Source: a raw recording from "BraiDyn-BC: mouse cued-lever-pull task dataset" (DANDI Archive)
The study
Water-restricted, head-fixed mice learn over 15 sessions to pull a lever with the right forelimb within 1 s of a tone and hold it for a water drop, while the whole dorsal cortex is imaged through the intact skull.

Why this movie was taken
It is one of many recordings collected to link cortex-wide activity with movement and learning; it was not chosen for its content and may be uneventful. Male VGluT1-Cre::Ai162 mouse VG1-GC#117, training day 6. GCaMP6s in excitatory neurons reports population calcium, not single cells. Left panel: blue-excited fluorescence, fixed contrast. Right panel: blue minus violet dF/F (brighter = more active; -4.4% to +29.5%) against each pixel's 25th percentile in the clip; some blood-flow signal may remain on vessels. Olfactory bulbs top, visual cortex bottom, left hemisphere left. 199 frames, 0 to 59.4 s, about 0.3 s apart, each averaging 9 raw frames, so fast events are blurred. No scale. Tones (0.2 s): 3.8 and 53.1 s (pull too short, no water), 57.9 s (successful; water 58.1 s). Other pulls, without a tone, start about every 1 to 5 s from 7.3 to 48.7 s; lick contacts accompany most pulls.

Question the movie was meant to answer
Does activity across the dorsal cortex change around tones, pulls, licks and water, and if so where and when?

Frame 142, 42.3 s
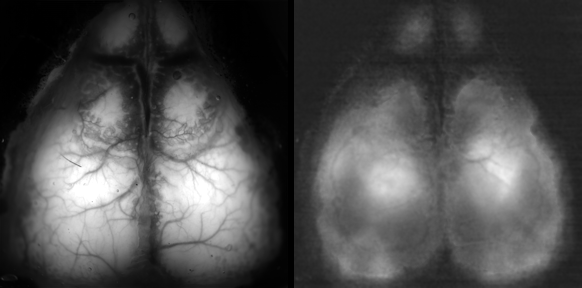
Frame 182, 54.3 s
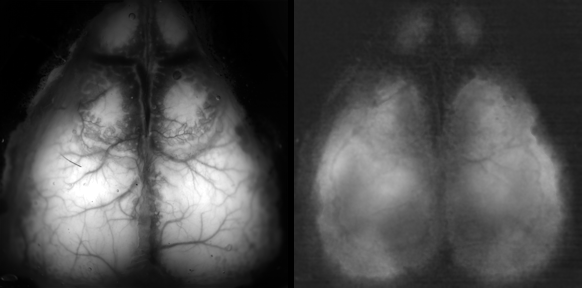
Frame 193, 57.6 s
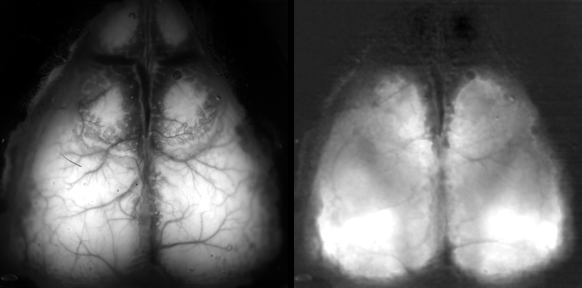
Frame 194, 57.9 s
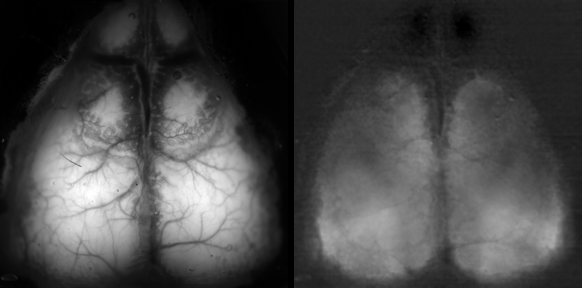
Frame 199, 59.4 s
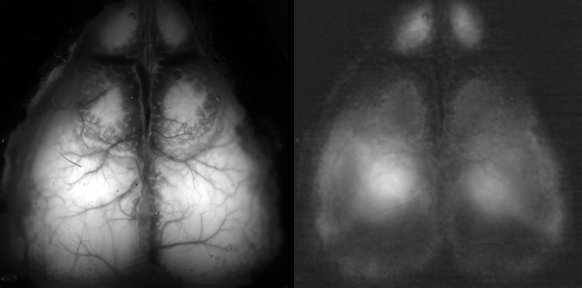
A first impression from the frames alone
Brief, near-synchronous posterolateral burst before the third tone and the rewarded pull. Seen: excitatory neurons across both hemispheres surge from 57.3 s, reach the display ceiling posterolaterally at 57.6 s, and lose about half the signal by 57.9 s while the bulbs are below reference. In the kymograph it is the narrowest bright event and the only one strongest at the posterior end of the line. It precedes the 57.9 s tone and 58.0 s pull, so neither starts it, and dark bulbs argue against a global light change. Inference: arousal, an unlogged visual stimulus, or an internally generated posterior volley leading into a pull. An interictal-like discharge fits less well, because those described recur and are usually largest anterolaterally.

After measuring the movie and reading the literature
Brief posterior cortex burst before one lever pull
For about half a second, visual and midline cortex on both sides of a mouse's brain lit up together just before a tone and a lever pull; similar bursts recur in a second mouse that was not pulling or licking, so a pull is not needed to produce this pattern, though what caused this burst is untested.

What could not be tested comes first: eye and face video, the violet movie, 30 Hz traces and electrocorticography were not available, so the cause is inferred. One event in one clip is described.

The event is real. Between 57.3 and 57.9 s excitatory-neuron calcium surges in both hemispheres, to about 29% in lateral visual and neighbouring cortex and 23-27% in V1 and retrosplenial cortex, with medial frontal cortex joining. It is the sharpest posterior event of the clip, 16.5 robust SD against 6.9. The left panel, unsaturated there, gives the same peak; inferred violet and motion are flat. Averaging nine frames blurs it but could not create it. About half the posterior signal is gone in 0.3 s, suggesting that firing had stopped by about 57.9 s.

The rise is 37-52% complete before the tone and near-synchronous, frontal cortex if anything ahead of V1. "Posterior" describes the peak, not the origin. The pull, about 0.1 s after the tone, was probably self-timed (inference).

Does the burst lead to the pull? The pattern does not need one. In mouse #73, with no pull or lick, the same map recurs in 9 episodes under an unselected rule; mouse #124 has 0 of 77 rising frames. Mouse #117 at rest has a match at 48.6 s and a posterior burst at 36.3 s, neither followed by a pull. Only 3 of 31 pulls in its two task clips have such a burst first. In favour, all 3 posterior-led bursts in those clips come 0.4-0.7 s before a pull, p 0.011-0.055 by window, chosen afterwards; of the other two, only one matches the map strictly. This is a lead.

The first reader set interictal-like discharge aside partly because such events recur. Brief, large events do recur in mice #117 and #73. At 2 SD #124 has none, but at 1.5 SD its day 15 clip has seven. Published epileptiform events can reach visual cortex. Against this, the maps vary, this one is largest where those are weakest, and the authors report none in these animals. Frames of 0.3 s cannot decide.

I settle on a spontaneous network volley (50%), with a pull trigger (17%), visual input or eye movement (15%) and interictal-like discharge (15%) as rivals. The nearest paper opened already reports resting bursts of visual and retrosplenial cortex, and bilateral ongoing activity is known. This is a clear but ordinary member of a known class, seen in 2 of 3 mice.

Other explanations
1. Posterior volley that prepares or triggers the pull, about 17%. For: 3 of 3 in task clips, p 0.011-0.055 by window. Against: 28 of 31 pulls lack it; the map occurs without pulls in #73 and #117 rest; post hoc. Not exclusive of a spontaneous origin. Test needed: all sessions of #117.
2. Visual input, blink or saccade, about 15%. For: visual areas dominate. Against: medial frontal and retrosplenial cortex rise together with V1; the day 14 32.1 s burst spares central V1 and the rest 36.3 s burst is lopsided, though those are other events; light shield fitted. Test needed: eye video.
3. Interictal-like discharge, about 15%. For: >10%, brief, bilateral. Sharp events covering >5% of cortex at the absolute 8% threshold: #117 day 6 5, rest 9, day 14 4, #73 11, #124 0 and 0. At a scale-free 2 SD threshold: 3, 6, 3, 4, 0, 0; but at 1.5 SD #124 day 15 has 7, so the contrast between mice depends on threshold. Rates are within the 0.1-0.5 Hz of PMC5604087. Against: shapes and sites vary; reported events are largest anterolaterally; Slc17a7-Cre;Ai95 0/7; the source paper reports no aberrant events. 0.3 s frames cannot resolve the width. Test needed: electrocorticography.
4. Tone response through a clock error, about 2%. Already 37-52% of peak before the tone; tones at 3.8 and 53.1 s evoke no such burst.
5. Light, motion, blood or averaging artefact, about 1%.

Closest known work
Nearest opened: PMC12871110 (passages; Shank3 preprint 2026): recurring resting motifs, including localized bursts of retrosplenial (motif 1) and visual cortex (motif 8), and motifs correlated with forepaw movement. Left as new here: only the combined visual-retrosplenial-medial frontal map at this size in Ai162 mice and the 3-of-3 timing before pulls.
PMC5604087 (opened; Steinmetz 2017): brief bilateral >10% events in GCaMP6 lines, occasionally in visual/retrosplenial cortex; largest anterolaterally, Ai162 not in the table.
PMC6510533 (passages; eLife 2019): ongoing bilateral fluctuations in all areas, without effect on detection; not this sharp burst.
PMC9671502 (passages; eLife 2022): cortex predicts self-initiated pulls seconds ahead, visual cortex latest/least informative; weighs against a visual trigger.
PMC5550430 (passages; Rossi 2017): picrotoxin-induced interictal events in V1 and higher areas; drug-induced, focal.
PMC7375907 (MacDowell and Buschman): not available, not read.

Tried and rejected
Display clipping (left panel gives the same 30%), light, motion and duplicated frames. Posterior-to-anterior propagation: not seen in this event at 0.3 s; the two day 14 bursts do start posteriorly one frame earlier. Tone as cause; tone-locking in #73 p 0.11.
Corrected in this version: my first template comparison used hand-picked frames (8 of 9 at r 0.76-0.86). The unselected version keeps the result for #73 but drops two of the three other posterior bursts of #117. Shifts up to 9 px inflate r; the 95th percentile of all frames is 0.62-0.70 in the #117 and #124 clips and 0.81 in #73, where the map is common. The sharpness detector flags lone midline blocks on day 14, and its contrast between mice weakens at 1.5 SD.
Averaging: nine raw frames per frame blunt and blur the burst and hide onset order below 0.3 s, but cannot create a three-frame 30% rise; the per-pixel 25th-percentile baseline is constant in time and cannot either.

